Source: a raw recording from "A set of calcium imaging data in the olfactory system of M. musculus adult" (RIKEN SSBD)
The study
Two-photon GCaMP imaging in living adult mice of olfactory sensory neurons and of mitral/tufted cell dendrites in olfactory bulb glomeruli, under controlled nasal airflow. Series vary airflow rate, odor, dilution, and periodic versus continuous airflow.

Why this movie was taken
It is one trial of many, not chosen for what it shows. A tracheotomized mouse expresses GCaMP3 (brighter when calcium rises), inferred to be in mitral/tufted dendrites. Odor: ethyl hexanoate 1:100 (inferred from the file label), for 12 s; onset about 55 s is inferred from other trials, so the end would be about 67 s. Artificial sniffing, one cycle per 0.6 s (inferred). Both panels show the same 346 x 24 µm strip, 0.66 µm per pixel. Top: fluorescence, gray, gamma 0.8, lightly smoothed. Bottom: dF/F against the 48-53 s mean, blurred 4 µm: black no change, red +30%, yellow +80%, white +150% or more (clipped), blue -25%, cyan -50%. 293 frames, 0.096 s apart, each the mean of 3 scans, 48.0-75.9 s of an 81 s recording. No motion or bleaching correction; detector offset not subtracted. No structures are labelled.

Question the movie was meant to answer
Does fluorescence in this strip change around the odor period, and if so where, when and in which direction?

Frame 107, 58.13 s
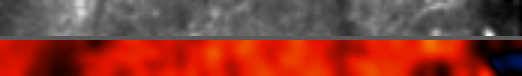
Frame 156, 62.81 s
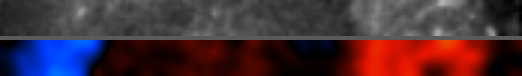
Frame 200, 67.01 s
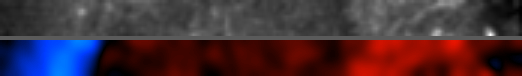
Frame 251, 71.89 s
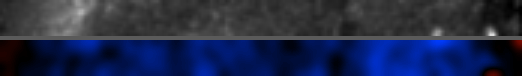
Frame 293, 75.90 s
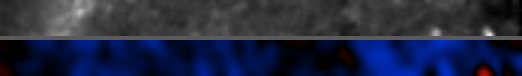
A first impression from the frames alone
The returning sniff rhythm is nearly inverted relative to the pre-odor rhythm. The frame-by-frame notes measured peaks returning 0.35-0.4 s later in the sniff than before odor, while the weak rhythms beyond the gap and in the middle territory kept their phase. The background gives a 0.6 s cycle, so this shift is about 210-240 degrees. It could therefore equally be an advance of about 0.2-0.25 s, or a sign inversion with a small lag. Inference: each sniff may now cut a dip into tonic tuft activity (feedforward inhibition) where it used to add a peak. That differs from simply losing an early input and keeping a late one. The summary reports the shift in two other trials of the same label. The later peaks reach baseline (territory near or slightly above its mean at 72.65 and 75.04 s), so the tufts are active again when the new phase is seen.

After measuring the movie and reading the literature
Glomerulus's sniff rhythm returns nearly inverted after odor
In three of three trials in one mouse, one spot in the smell center that a strong odor had silenced resumed pulsing with each artificial sniff, but with peaks near where its troughs had been, while its neighbors kept their timing; why is not known.

What cannot be tested comes first. With strictly periodic sniffs, no airflow record and no receptor-axon imaging, delay, advance and inversion cannot be told apart. All counts come from one glomerulus-sized territory in one mouse with one odor.

In this tracheotomized mouse, given one artificial sniff every 0.6 s, the territories brighten with each sniff before odor. The brightest (A) swings by about 16%. Ethyl hexanoate excites A strongly, then drives it about 40% below baseline in this trial. Some 3-5 s after the inferred odor end it climbs back and pulses with the sniffs again.

The first reader's observation holds in 3 of 3 trials. Before odor, 33 of 33 sniffs fall within 0.022 s of A's mean phase; on return, 24 of 24 are delayed by 0.33-0.44 s. All 45 blocks inside A are delayed by 0.36-0.42 s, whereas none of 135 neighbor blocks shifts by more than 0.15 s. The neighbors thus act as internal clocks. A's modulated counts exceed theirs severalfold. The dark right margin shows irregular phases that differ between trials, on a rhythm too weak to use. Axial motion was not measured directly.

The timing needs correcting. By 57 s, while A's fluorescence is falling from its peak, its ripple is already 0.22-0.31 s late, and a test ripple injected on that fall is recovered without bias. It stays near antiphase through suppression, then rotates on to about 0.40 s. The other trials open with the original phase. In this trial and trial 17 the mean on return is 92-96% of baseline; in trial 20 it is 130%. Mean fluorescence therefore does not reveal the altered timing.

The mechanism is inferred. I slightly prefer weakened early excitation leaving a delayed drive (45%) over inversion by inhibition (35%). The post-odor wave keeps a quick rise and so excludes brief dips, but simulated half-cycle dips and half-cycle excitations look alike. The near-exact antiphase during suppression favors inversion; the later rotation past antiphase does not. A delay that grows as amplitude recovers also counts against weak drive alone.

The nearest opened paper shows that weakened excitation delays tufted-cell signals by 257 ms. Others report phase advances during odor and inverted post-odor population responses. What remains new is an odor aftereffect on the timing of odor-free sniffs. The probable source paper could not be read, so this novelty is provisional. An omitted sniff after odor, and imaging of the receptor axons, would decide between the accounts.

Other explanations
1. Sign inversion: each sniff cuts a dip into tonic tuft activity (about 35%). For: the near-exact antiphase at 60-67 s, and post-odor troughs above the silenced floor (main: 0.82 against 0.61), so there is activity to cut into. Against: brief dips do not fit the waveform, and the shift passes antiphase to 0.40 s, so an added, growing lag is needed. A broad dip is not excluded.

2. Receptor axons themselves change phase, through adaptation or residual odor (about 15%; it overlaps the preferred account). Untested. The neighbors' stable phase argues against a change in airflow common to all, not against a receptor-specific one.

3. Motion, focus, scatter or bleed (under 3%). Sniff-locked lateral shift over the left region is 0.11-0.14 px before and 0.08-0.14 px after odor. Against this: the field does drift by 0.2-1.1 px, and axial motion was not measured directly. A slow drift cannot make a 0.6 s rhythm, and the delay is uniform in 45 of 45 blocks of A with 0 of 135 in the neighbors.

4. Indicator lag (under 2%). A first-order lag cannot exceed a quarter cycle (0.15 s).

5. Clock error or a changed sniff period (under 1%). B, C and D hold phase in the same frames.

6. Display processing (under 1%): see tried_and_rejected.

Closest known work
NEAREST OPENED: PMC8578712. Mouse bulb, artificial inhalation; blocking glutamate receptors weakened superficial tufted responses and delayed inhalation-linked calcium peaks by 257 ms. Same: sniff-locked peaks become late when excitation is weakened. Differs: drug block and odor responses. Left as new: a near-inversion of the odor-free sniff rhythm produced by an odor itself, confined to one territory, outlasting the odor while mean fluorescence is near baseline.

PMC7378796 (opened): tufted and mitral cells lock to different sniff phases without odor, and mitral spikes advance during excitatory odors. Same: phase depends on cell type and excitation. Differs: shift during odor; no persistent near-inversion afterwards.

PMC13066794 (opened in passages): mouse glomerular dendrites show OFF responses anticorrelated with ON responses for seconds. Same: aftereffect in M/T dendrites. Differs: inversion of population mean response; the passages found show no sniff phase.

PMC5719977 (opened in passages) and PMC3610170 (opened in passages): adaptation and habituation of M/T responses; no post-odor phase change in the passages found.

PMC13116878 (opened in passages): airflow-driven basal glomerular activity, not phase-resolved there; it cites Iwata 2017.

PMC5179112 (not opened, abstract): respiration-linked excitation followed by inhibition in mitral/tufted cells.

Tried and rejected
Could the processing have made it? 
- Each frame averages 3 scans (0.096 s), about 6 frames per sniff, above the sampling limit for 1.67 Hz. This blurs the waveform, which weakens the rise-time test, but cannot shift one territory by over half a cycle.
- Phase was measured in the gray panel, not in the baseline-dependent dF/F panel. Gamma was inverted; the unsubtracted offset changes percentages, not phase.
- Clipping in A is 0 before odor and at 70-76 s, but 7.5-9.1% of pixels at 55.2-57 s and at most 0.05% at 57-60 s. The early shift is therefore claimed only from 57 s.
- Detrending: a pre-phase ripple injected on the falling trend came back at 0.000-0.002 s in all three trials.
- The excerpt ends at 75.9 s, so return to the original phase is not seen; it is inferred from the start of later trials.
- Duplicate frames: none.

Also tried: clock drift (rejected with B-D); rigid registration (first attempt failed on a library argument; redone); bleed-through.

Not runnable: separating delay, advance and inversion with strictly periodic sniffs; direct axial motion; receptor axons; other odors or mice.

